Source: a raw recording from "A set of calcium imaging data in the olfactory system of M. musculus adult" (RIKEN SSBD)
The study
In vivo two-photon GCaMP imaging (Olympus FV1000) in adult mice, at several stages of the olfactory system: sensory neuron cell bodies, their axon terminals in glomeruli, and mitral/tufted cell dendrites and cell bodies. The experiments compare activity during nasal airflow (natural breathing, artificial sniffing or continuous flow) and during odors at several dilutions.

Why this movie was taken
It is one recording of this collection, with an increase in nasal airflow as the stimulus; flow rates and stimulus times are unknown. It shows olfactory bulb glomeruli; that the signal comes from mitral/tufted cell dendrites is inferred, and the GCaMP variant is not recorded. Both panels show the same 509 x 509 µm field (1.99 µm per pixel). Left: fluorescence in gray, fixed contrast, lightly smoothed. Right: dF/F against the mean of 30-40 s, blurred, detector offset not subtracted; black no change, red +30%, yellow +80%, white +150% or more, blue -25%, cyan -50%. There are 169 frames, 0.429 s apart, 0.0 to 72.1 s of a 73 s recording, as a 3-frame running mean. There is no motion or bleaching correction. Single sniffs cannot be resolved, and fast flicker or banding may be aliasing. The recording may be uneventful.

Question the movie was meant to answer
Does glomerular calcium signal change when nasal airflow is increased, and if so, where, when and in which direction?

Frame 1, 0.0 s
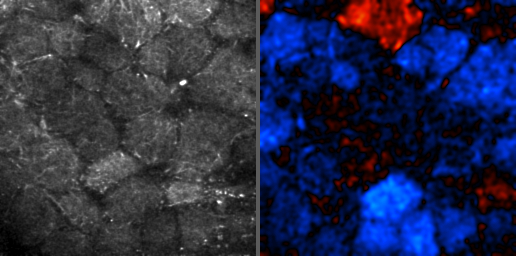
The olfactory bulb's glomeruli fill this field as rounded territories roughly 100 µm across, with fine bright processes inside that fit the tufted dendrites of mitral/tufted cells. The darker seams between them probably hold mostly unlabelled juxtaglomerular cells and glia. Each glomerulus normally collects axons from sensory neurons expressing one odorant receptor. Those axons release glutamate onto the tufts, while periglomerular and short-axon cells add inhibition within and between glomeruli. GCaMP reports the resulting dendritic calcium, so a glomerulus can move up or down.

Other work shows that many olfactory sensory neurons also respond to the mechanical force of airflow, through the same cAMP pathway that odors use. Raising nasal flow therefore tests whether air alone excites some glomeruli and suppresses others.

The glomeruli already differ from one another. Relative to their own 30-40 s level, one large glomerulus at the upper edge carries about 30% or more extra calcium signal, while a cluster near the lower edge and several along the upper and lateral borders sit lower. Many central ones are near reference. Because these differences follow glomerular outlines, they probably reflect channel-specific activity rather than uniform drift. The reference comes later and the flow times are unknown, so "low" here means only less than at 30-40 s, not inhibited.

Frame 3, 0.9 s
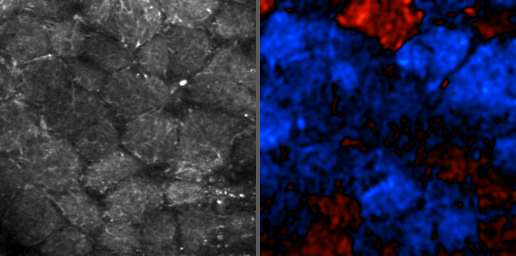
A group of glomeruli in the lower part of the field gains dendritic calcium within about a second, probably because their mitral/tufted tufts received a burst of sensory input, such as one breath. The glomerulus that was furthest below its reference recovers much of the gap, its lower neighbours also rise, and territories to either side move from near or below reference to slightly above it. The first two time points barely differ, so the rise comes late, and three-frame averaging probably blurs a sharper onset.

Many central glomeruli slip slightly lower, while the upper glomerulus stays high and its neighbours stay low. That could mean glomerulus-specific drive, with some channels decaying from earlier input. However, if scanning runs from top to bottom, a field-wide rise beginning mid-frame would also appear first in the lower field. Whether the upper glomeruli follow should help decide. Nothing here yet ties the rise to increased airflow.

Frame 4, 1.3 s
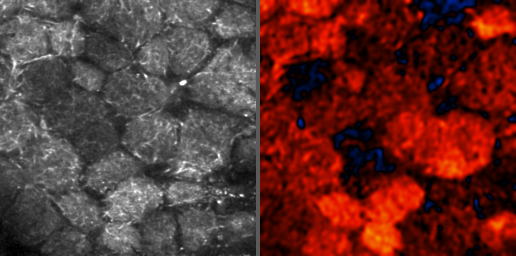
Mitral/tufted tufts across most of the field now gain calcium together, as expected if one shared input, such as an inhalation or a flow step, excites many receptor channels at once. The upper and lateral glomeruli have joined, swinging from 12-20% below reference to slightly above it. The lower-first order I described is therefore probably largely the scan catching a shared onset, not a spread of activity.

Amplitude still follows glomerular identity. The lower cluster rises most, from near or up to about 16% below reference to 30-45% above, and the paired glomeruli right of centre reach about 25%. A few dim glomeruli on the left and in the centre hardly respond, so they now stand out beside brighter neighbours. The large upper glomerulus does not join: it slips only from about 17% to 15% above reference, perhaps because earlier input is fading or short-axon and periglomerular cells inhibit it.

Such different behaviour within unmoved borders argues against simple focus drift. Whether the rise persists should help separate a breath from sustained flow.

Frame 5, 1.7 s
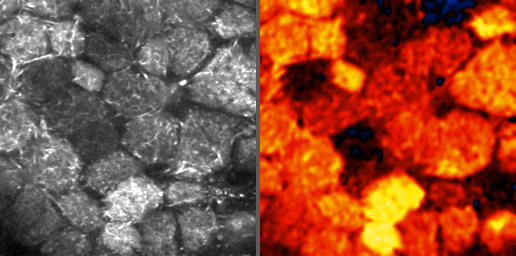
Mitral/tufted tufts keep gaining calcium, and the shared rise now separates into strong and weak channels. The two adjoining lower glomeruli reach about 85-100% above reference. The large wedge-shaped glomerulus at the right border climbs from barely above reference to roughly 50%, and the small glomerulus beside the dim left one rises similarly. The pair right of centre gains less, so its response is smaller or levels off sooner. Scan order and three-frame averaging prevent a finer ranking of onsets.

Sharp steps at glomerular borders, with the seams staying near reference, fit receptor-specific input better than an overall brightness change. The dim left and central glomeruli only drift toward or slightly past reference, perhaps through out-of-focus light from active neighbours. The large upper glomerulus keeps sliding, to about 10% above reference, while a patch beside it stays just below, so neither joins the excitation; inhibition is possible but unproven.

The field has climbed by nearly equal steps at 1.3 and 1.7 s. A three-frame average makes exactly that of a single abrupt onset, so the continued climb does not show overlapping sniffs or building flow.

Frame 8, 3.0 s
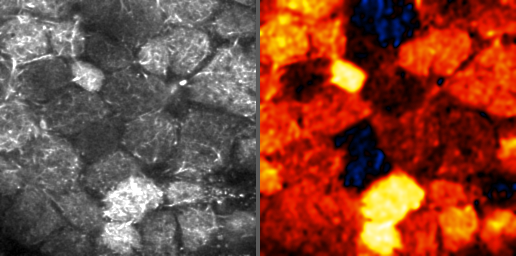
Mitral/tufted tufts pass a shared calcium peak near 2.1 s, and the glomeruli then split by how long they hold it. The wedge-shaped glomerulus at the right border falls from roughly 70% to 36%, while the pair right of centre and the central glomerulus above it sink toward reference, as expected if a brief input has weakened and calcium is clearing. In contrast, the two adjoining lower glomeruli and the small one beside the dim left glomerulus stay about 100% or more above reference, and a small lower-right glomerulus holds near 55%. Because neighbours differ, indicator decay alone cannot explain the split; longer receptor input or tuft depolarization probably sustains some channels, while adaptation or periglomerular inhibition shortens others.

An odor recording of this same field shows almost the same rise at nearly the same time, with the same ranking of glomeruli (correlation 0.98). The response therefore probably marks something common to the start of both recordings, such as nasal flow being switched on, rather than the increase in flow.

The large upper glomerulus and a dim central one drop slightly below reference, which fits lateral inhibition but could be fading earlier activity. The patch beside the upper one, which I said did not join, rises late to about 10% above reference.

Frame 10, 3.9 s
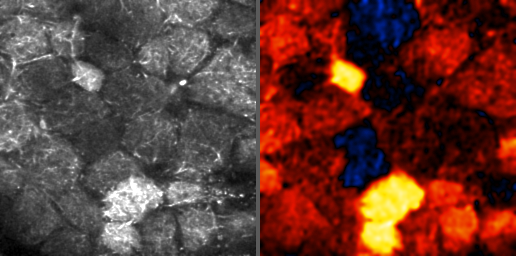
Most mitral/tufted tufts keep losing calcium, as expected if the shared input has weakened, or receptors are adapting to it, and the dendrites are clearing what entered. The wedge-shaped glomerulus at the right border drops from roughly 36% to 17% above reference and the pair above it from about 40% to 13-26%, fading steadily. The upper-left glomeruli fade too, so the decline is widespread. No second rise interrupts it, which argues against strong, sustained excitation in these channels.

The two adjoining lower glomeruli stay near 100%, and the small one beside the dim left glomerulus dims only slightly, to the same level. Their longer hold probably reflects continuing receptor input or prolonged tuft depolarization, although slow clearance from a larger calcium load could contribute.

The large upper glomerulus and the dim central one stay about 5% below reference. The central glomerulus between them is different: it shared the early peak, reaching about 30%, and has now dropped back to reference. Lateral inhibition could outlast the excitation, but less out-of-focus light from fading neighbours would also lower these dim territories.

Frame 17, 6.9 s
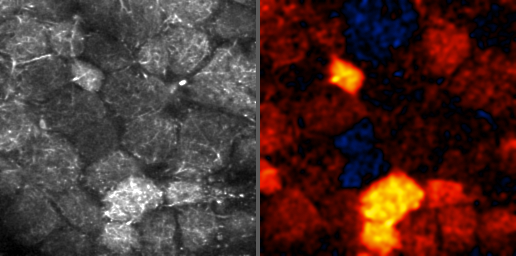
The longest-lasting channels now lose calcium too, suggesting that whatever prolonged their tuft depolarization is weakening. The small glomerulus beside the dim left one falls from about 100% to roughly 65% above reference, and the two adjoining lower glomeruli slip from about 100% to nearer 70%. This gradual loss, after several seconds near peak, is probably too slow for indicator decay alone, so residual receptor input or recurrent excitation among the tufts may be tapering. Weaker channels keep drifting toward reference, though the upper-right glomerulus and the elongated one beside the lower pair hold near 20-30%.

The central glomerulus dips about 4% below reference around 5 s and is back by 6.9 s. A change that small is within its ordinary fluctuation, so it cannot show inhibition coming or going. The large upper and dim central glomeruli remain about 5% below reference; the upper one began 20% above it, so either inhibition or the end of whatever drove it at the start could hold it there. No second shared rise appears.

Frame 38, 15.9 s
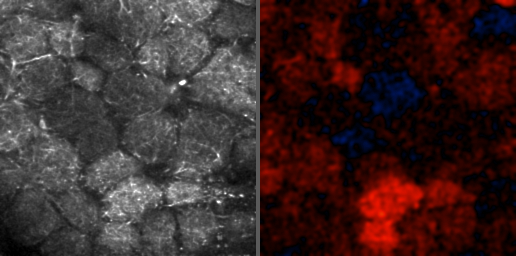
The mitral/tufted tufts in the longest-lasting channels keep winding down over about nine seconds, without a second shared rise. The two adjoining lower glomeruli fall smoothly from roughly 70% to 25% above reference, and the small one beside the dim left glomerulus from about 65% to near 15%. Known GCaMP variants usually clear faster than this, so sensory input or tuft depolarization is probably tapering, perhaps through receptor adaptation or presynaptic inhibition.

Other early responders level off instead of returning to where they began. The upper-left and wedge-shaped right glomeruli settle 4-10% above reference, although they opened 12-20% below it. A smaller tonic drive therefore probably persists, as expected if air keeps flowing past partly adapted receptors; sustained flow is compatible with the lost peak.

The large upper glomerulus climbs from about 5% below reference to just above it, and the dim central one recovers partly. Recovery while active neighbours fade fits lifting lateral inhibition and is the opposite of what losing out-of-focus light would do, but the changes are small enough for slow baseline drift. The central glomerulus between these two stays slightly low and fluctuates.

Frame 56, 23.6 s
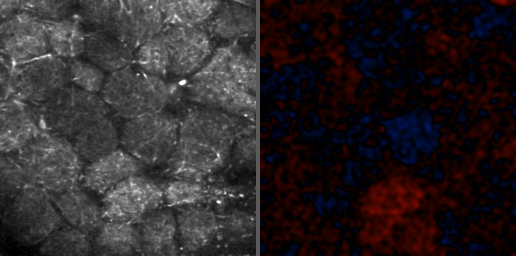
The mitral/tufted tufts are returning toward their later reference level, and no new shared excitation appears. The two adjoining lower glomeruli decline from roughly 25% to under 10% above reference, while their neighbours and the wedge-shaped right glomerulus settle close to it. The drive prolonging these channels is probably almost spent, although slow baseline drift could now contribute.

With the large response fading, small asynchronous dips of about 3-5% become easier to see. The large upper glomerulus drops around 18.5-19.7 s and partly recovers. The one just above the lower pair dips at about 22.3 s and is back by 23.6 s, when the left member of the pair right of centre is low instead. Their glomerular outlines suggest channel-specific fluctuations, perhaps from ongoing breathing or flow sampled unevenly, or local inhibition, rather than pixel noise.

The upper glomerulus dips again while active neighbours keep fading, which weakens my earlier reading of its recovery as lifting lateral inhibition. None of these brief dips clearly marks an airflow change.

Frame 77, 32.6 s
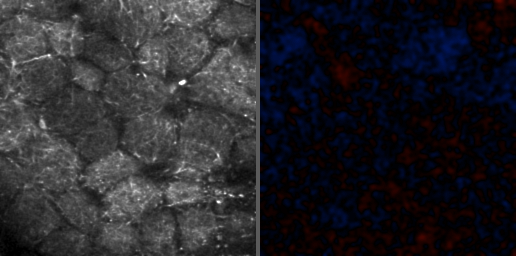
The mitral/tufted tufts of the two adjoining lower glomeruli, the longest-lasting channels, finish returning to their later resting level, so the drive that prolonged their response has probably run out. Their last stretch is uneven: they hover around 7-15% above reference until about 26.6 s, then fall to within a few percent by about 29 s. A slight bump near 24.5-24.9 s also touches neighbours to the left and right. It could be a weak shared breath, but it is no larger than the ongoing fluctuations. Because the movie has now entered the 30-40 s reference window, being near reference is partly built in and does not prove true rest.

Single channels still fluctuate on their own. The central glomerulus dips about 5% overall, nearer 10% at its deepest, at 28.3 s within its own outline and is back near reference by about 30 s, while several upper glomeruli sit slightly low at 32.6 s. Brief local inhibition or unevenly sampled breathing could produce such dips. No widespread response like the first one marks a new airflow increase.

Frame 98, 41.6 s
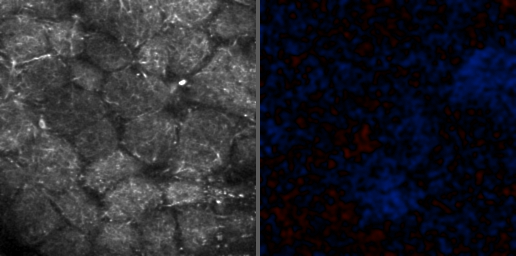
The mitral/tufted tufts stay near their resting calcium level for most of this interval, with no widespread excitation that would signal renewed airflow drive. Until about 38.6 s only weak, shifting fluctuations of the kind seen earlier appear, and the low upper glomeruli from 32.6 s recover by 34-35 s. The reference window partly forces this quiet average.

Near the end, two of the early strong responders go down slightly. The wedge-shaped right glomerulus and the upper of the two adjoining lower ones sit about 5% below reference by 40.3-41.6 s, the wedge within its own border, and the central glomerulus slips more weakly. The lower of the adjoining two does not follow, and the dim central glomerulus sits slightly above reference, so uniform bleaching does not explain the pattern.

These channels may be losing a small tonic drive or receiving inhibition. The drop is hardly larger than earlier fluctuations, so its persistence will matter.

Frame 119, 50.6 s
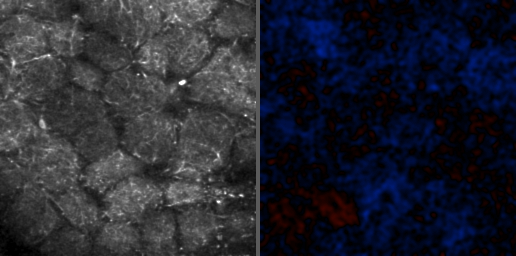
No new airflow-like excitation recruits the mitral/tufted tufts; instead, some early strong responders settle at a slightly lower calcium level. The upper of the two adjoining lower glomeruli stays below reference throughout, mostly by 5-8% and by about 10-12% around 48.5-49.8 s; its lower partner follows more weakly, by about 3-5%. The wedge-shaped right glomerulus is near reference at 42.5 s but 3-5% low again from 47.6 s. The drop therefore outlasts a brief pause in breathing. It could reflect reduced tonic input, sustained inhibition, or the last tail of the first response, in which case I placed that return to rest too early at 32.6 s.

Other channels fluctuate independently. The dim left glomerulus rises about 5% at 46.4 s within its own border and is back near reference by 48.9 s, while the central one goes from slightly high to low. The left neighbour of the lower pair sits slightly above reference at several times, including 50.2-50.6 s. Uniform bleaching cannot produce these opposite changes, though it may add to the declines.

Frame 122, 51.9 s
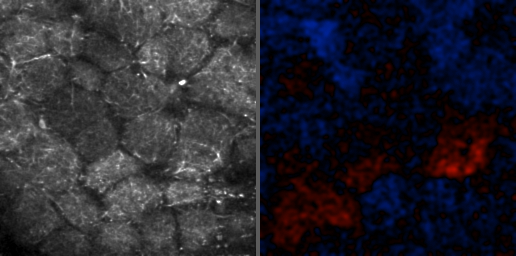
A new calcium rise begins in a few mitral/tufted tufts, probably because renewed sensory input is reaching them. One glomerulus of the pair right of centre rises between 51.5 and 51.9 s from near reference to about 5% above it, and about 10% in its lower part. That is small but well outside its quiet fluctuation. Its partner hardly changes, although both rose in the first response. A small glomerulus on the upper border of the low pair goes from reference to about 5% above. The slightly raised left neighbour of the low pair and the glomerulus beyond it gain a few percent.

The strongest signal is in the lower part of the rising glomerulus, as expected if top-to-bottom scanning caught a fast onset midway. The three-frame average would then show only a fraction of it. Yet some glomeruli scanned still later, including one early strong responder, remain about 5% low, so this may also be selective. Increased airflow favouring other channels, or a strong breath, could explain it; inhibition may be holding some glomeruli down. Recruitment and persistence should help separate these.

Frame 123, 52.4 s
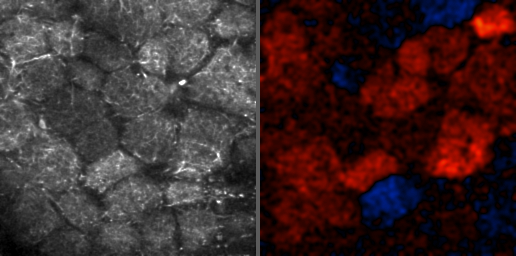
Mitral/tufted tufts across most of the field now gain calcium within one or two time points, so the rise that looked selective at 51.9 s was probably the scan catching the start of a widely shared input. The upper and central glomeruli, near or up to about 10% below reference before, reach roughly 10-15% above it. A small one at the upper-right corner jumps to about 30%, while the glomerulus right of centre that led reaches about 16%. The odor recording of this field also breaks into a new response within the same half second, so this onset probably marks a scheduled stimulus, here the airflow increase, rather than a chance breath.

The upper of the two early long-lasting lower glomeruli instead falls further, to about 10% below reference within its own outline. Scan order cannot explain this, because its neighbours above and to the left are above reference and their scattered light would raise it. Feedforward or lateral inhibition through periglomerular and short-axon cells fits well. A glomerulus at the upper edge and a small one left of centre are slightly low too, but both were low already.

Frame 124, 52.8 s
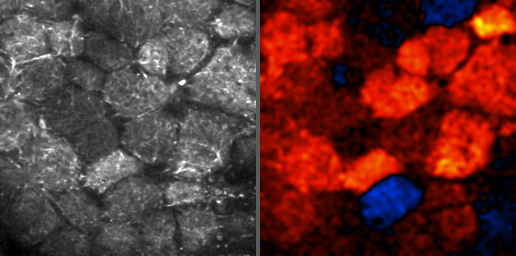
Mitral/tufted tufts keep gaining calcium across most glomeruli, so the shared drive is broad. Three-frame averaging stretches even an abrupt onset over about this long, and the steps from 51.9 s are nearly equal, so a single sharp step of input is enough. The central, upper and wedge-shaped right glomeruli roughly double or triple their rise, to about 25-35% above reference. The upper-right corner glomerulus reaches about 55%, more in its brightest processes, and the leading one right of centre about 30%, again more in its lower part. Its partner stays near 10%, so these adjacent channels, similar in the first response, now differ clearly.

The inhibited-looking lower glomerulus deepens to about 15% below reference, with a sharp border against excited neighbours. The upper-edge glomerulus also remains about 8% low. Scattered light should raise both, so feedforward or lateral inhibition remains the best fit, though withdrawal of tonic receptor input is possible. The small one left of centre moves to reference, so its suppression is not yet secure. Persistence must distinguish increased airflow from a breath.

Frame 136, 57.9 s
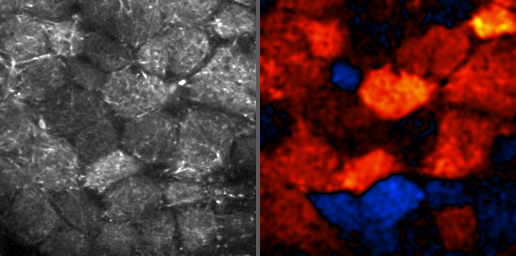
The mitral/tufted tufts reach a shared peak around 53.2-54.5 s, then most lose calcium slowly. The upper-right corner glomerulus peaks near 90% above reference and the central one near 60%, and at 57.9 s they still hold about 50% and 40%. The upper pair and the glomerulus right of centre fade sooner. Excitation lasting over five seconds favours maintained airflow with receptor adaptation over one breath. In the odor recording the same time window recruits a different set of glomeruli, with no detectable similarity (correlation 0.19). The pattern therefore belongs to this stimulus.

Suppression meanwhile spreads to more channels. The left neighbour of the low lower glomerulus, which had responded only briefly at the start, falls below reference at 53.6 s and deepens to about 11% by 54.5 s. It begins falling while most of the glomeruli around it are still brightening, so fading scattered light cannot explain it; lateral inhibition, perhaps masked at first by excitation, fits better, and short-axon cells are known to inhibit mitral cells of other glomeruli (PMC6565375). The small one left of centre also deepens to about 11%, so its suppression now looks real. The second early long-lasting glomerulus, below the first, barely responds and slips about 7% low. The upper-edge glomerulus instead returns close to reference, so suppression too has channel-specific timing.

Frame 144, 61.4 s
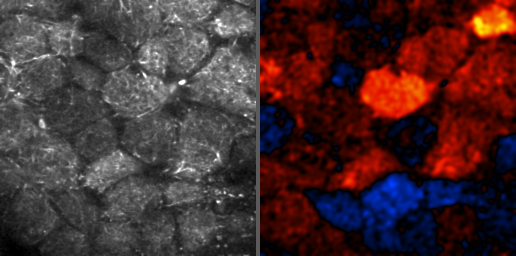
The excitation now narrows to a few channels, as most mitral/tufted tufts lose calcium while two hold theirs. The wedge-shaped right glomerulus and several on the left fall from roughly 15-30% to 6-20% above reference, probably through receptor adaptation or presynaptic inhibition. The upper-right corner glomerulus stays between 50 and 60%. The central one dips to about 26% around 59.7 s, then returns to nearly 40% while many neighbours fade. That small rebound suggests continuing or repeated sensory input to this channel rather than slow indicator clearance alone, though unevenly sampled flow could produce it.

Suppression also separates by channel. The suppressed lower glomerulus stays about 15% low, part of which predates this response, and its left neighbour about 8%; the elongated one on its other side has now joined them near 10% low. The small glomerulus left of centre instead recovers more than halfway, although the central one beside it stays active, so its inhibition probably follows other, fading channels. A left-border glomerulus is slightly under reference and the one just below the central glomerulus is down to it, but less scattered light from fading neighbours could contribute.

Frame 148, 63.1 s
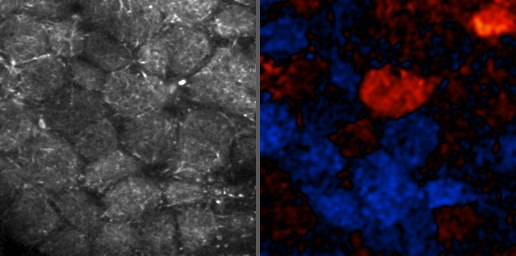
Mitral/tufted tufts across most of the field lose calcium abruptly, probably because the shared sensory drive stops or weakens sharply. Most channels hold steady until about 62.2 s, then drop over the next two time points, much faster than their earlier fade. The wedge-shaped right glomerulus and the leading one of the pair right of centre fall close to reference, while the latter's partner, below the central glomerulus, and several on the left go 5-10% below it. The central glomerulus falls from about 38% to 17%, and the upper-right corner one from nearly 60% to about 33%.

This sudden end implies that input was still arriving until then, so adaptation had only partly reduced it. An onset near 52 s and an end about 10 s later fit a sustained airflow step, and the odor recording's response also ends at about 62 s, which makes a chance breathing pause unlikely. The suppressed lower glomerulus does not fall with the others, which argues against uniform dimming, and is no lower than a second earlier. Its left neighbour does slip, from about 7% to 12% below, so the suppressed channels do not behave alike.

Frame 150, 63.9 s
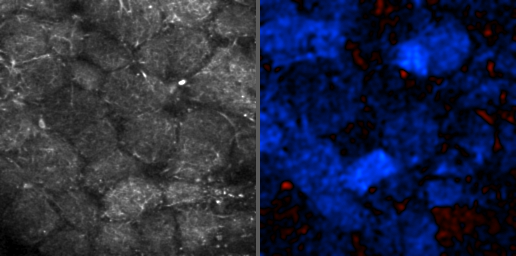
The shared sensory drive appears to have ended, and mitral/tufted tufts now undershoot their earlier level. The two longest-held channels clear: the central glomerulus falls from about 17% above reference to just below it, and the upper-right corner one from about 33% to reference. Such rapid clearance shows that the indicator can follow calcium down within a second or two, so their preceding plateau probably needed continuing input.

The upper pair drops from near reference to about 15-25% below it, deepest in the left member, and a small glomerulus above the lower pair falls to about 23% below. Receptor adaptation leaving less tonic drive, persisting inhibition or reduced flow could cause this.

The suppressed lower glomerulus instead rises from about 12% below reference to within 4% of it. Its opposite movement rules out uniform dimming and fits inhibition lifting as the excited channels fall silent. Its left neighbour and the elongated glomerulus on its other side do not recover yet; both stay about 12% low. An airflow step ending near 62 s remains the best account.

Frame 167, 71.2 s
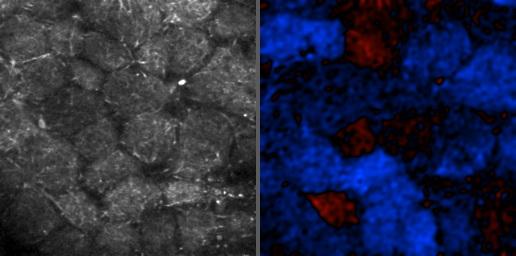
As the shared excitation ends, one glomerulus gains dendritic calcium strongly and almost alone, possibly because its mitral/tufted tufts rebound once inhibition lifts. This is the left neighbour of the suppressed lower glomerulus, itself suppressed during the response. It crosses reference by 65.2 s, reaches about 15-20% above it between 66.5 and 70.0 s and weakens to 8% by 71.2 s. Its sharp border and quiet neighbours argue against a new shared breath or focus shift. In the odor recording the same glomerulus also rises, to about 15%, after its stimulus ends, although it was hardly suppressed there. An offset response is therefore likely, but it need not depend on prior inhibition.

The suppressed lower glomerulus itself does not overshoot: it stays within a few percent of reference for most of the interval, then slips about 15% below by 71.2 s. The inhibition-lifting account therefore does not hold equally for both.

The left one of the upper pair recovers from nearly 30% to about 10% below reference, as expected if an undershoot wears off, and the glomerulus above the lower one recovers slightly. Two dim glomeruli near the centre and top drift a little above reference. The wedge-shaped right glomerulus stays 10-14% low, so lower tonic drive may persist there; slow drift could contribute.

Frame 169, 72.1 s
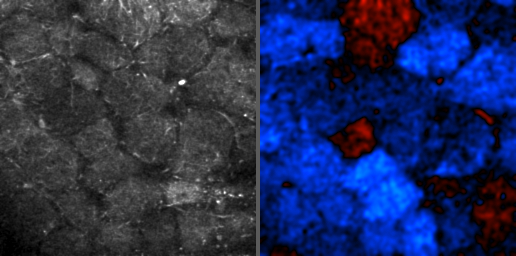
The isolated rebound ends abruptly as tonic drive to many mitral/tufted tufts falls sharply. The rebounding glomerulus drops from 8% above reference to just below it at 71.6 s and about 18% below by 72.1 s. The suppressed lower glomerulus beside it and the one above deepen to about 30% below, and both members of the upper pair fall to about 25% below. This shared decline is faster than drift or bleaching would predict.

Two channels clearly move the other way. The large upper glomerulus rises to about 10% above reference across its whole territory, and the dim central one to about 9%. Their opposite behaviour fits periglomerular or short-axon inhibition relaxing as shared input falls. The opening frames showed a similar upper-high, neighbours-low state.

The odor recording of this field ends with the same drop, starting at the same moment in largely the same glomeruli. A chance breathing pause is therefore unlikely; baseline nasal flow being switched off is a better guess, with the opening frames showing the state before it was switched on. On that reading the 52-62 s response, mostly excitation with selective suppression, is the airflow increase.

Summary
Each glomerulus gathers axons from sensory neurons that usually share one odorant receptor. These axons excite mitral/tufted tufts, while local interneurons can inhibit them. GCaMP reports the resulting calcium, here inferred to be dendritic.

The movie opens with many tufts low and the large upper glomerulus high. A shared rise begins near 0.9 s and peaks around 2 s. Two adjoining lower glomeruli and a small left-of-centre one hold about 100% above reference for seconds, then decline over 20-30 s, probably because their input or depolarization tapers. Others fade sooner, but many settle 10-20% above their opening level, so some tonic drive probably remains.

After a quiet stretch, a second response runs from about 52 to 62 s, strongest in the upper-right corner and central glomeruli. The upper of the two lower glomeruli, its left neighbour and the small left-of-centre one go down. The excitation ends abruptly and many channels undershoot, while the left neighbour rises almost alone at 65-70 s. From 71 s many fall together toward their opening level.

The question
Yes, very probably: glomerular calcium changes at 52-62 s, in a direction that depends on the channel. The stimulus time is not recorded, but the odor recording of this same field also has a new response from 51.9 to about 62 s, in a different set of glomeruli (correlation 0.19). That window is therefore probably the scheduled stimulus, here the airflow increase.

Of 28 glomeruli measured, 18 rise more than 10% near the peak and 4 average more than 5% below reference, the deepest about 20%. The rise is a step within about a second, fades slowly to a plateau and ends sharply. Opposite changes within neighbouring borders rule out uniform dimming. In earlier work airflow alone drove about half of glomeruli at the sensory axons, and more in mitral dendrites (PMC13116878).

The 0.9-3.9 s response is broader and larger but is nearly identical in the odor recording (correlation 0.98), so it belongs to the start of the protocol, perhaps baseline flow being switched on. One trial and no flow trace leave both assignments inferred.

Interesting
1. The two responses recruit different channels. The small left-of-centre glomerulus and the upper of the two lower ones are among the strongest at 3.9 s but suppressed at 57.9 s, while the other lower one barely responds. The central glomerulus peaks only briefly near 30% in the first response but is among the strongest in the second. I am confident of the differences. If the first response is flow starting, receptor adaptation or lateral inhibition may make an increase in flow unlike its onset. Graded flow steps in odor-free air while imaging receptor axons would test this.

2. The field at 72.1 s partly resembles that at 0.0 s (correlation 0.59 across glomeruli), and the odor recording starts and ends the same way. This may be the state without baseline flow, with the upper channel released from inhibition. The recurrence is clear, its cause a guess. Blocking and restoring flow, with and without local GABA blockers, would test it.

3. The glomerulus rising at 65-70 s is the left neighbour of the long-lasting lower pair. It could be rebounding from inhibition, but it also rises after the odor, which hardly suppressed it, so an offset response without prior inhibition is possible. Repeated flow offsets would separate these.

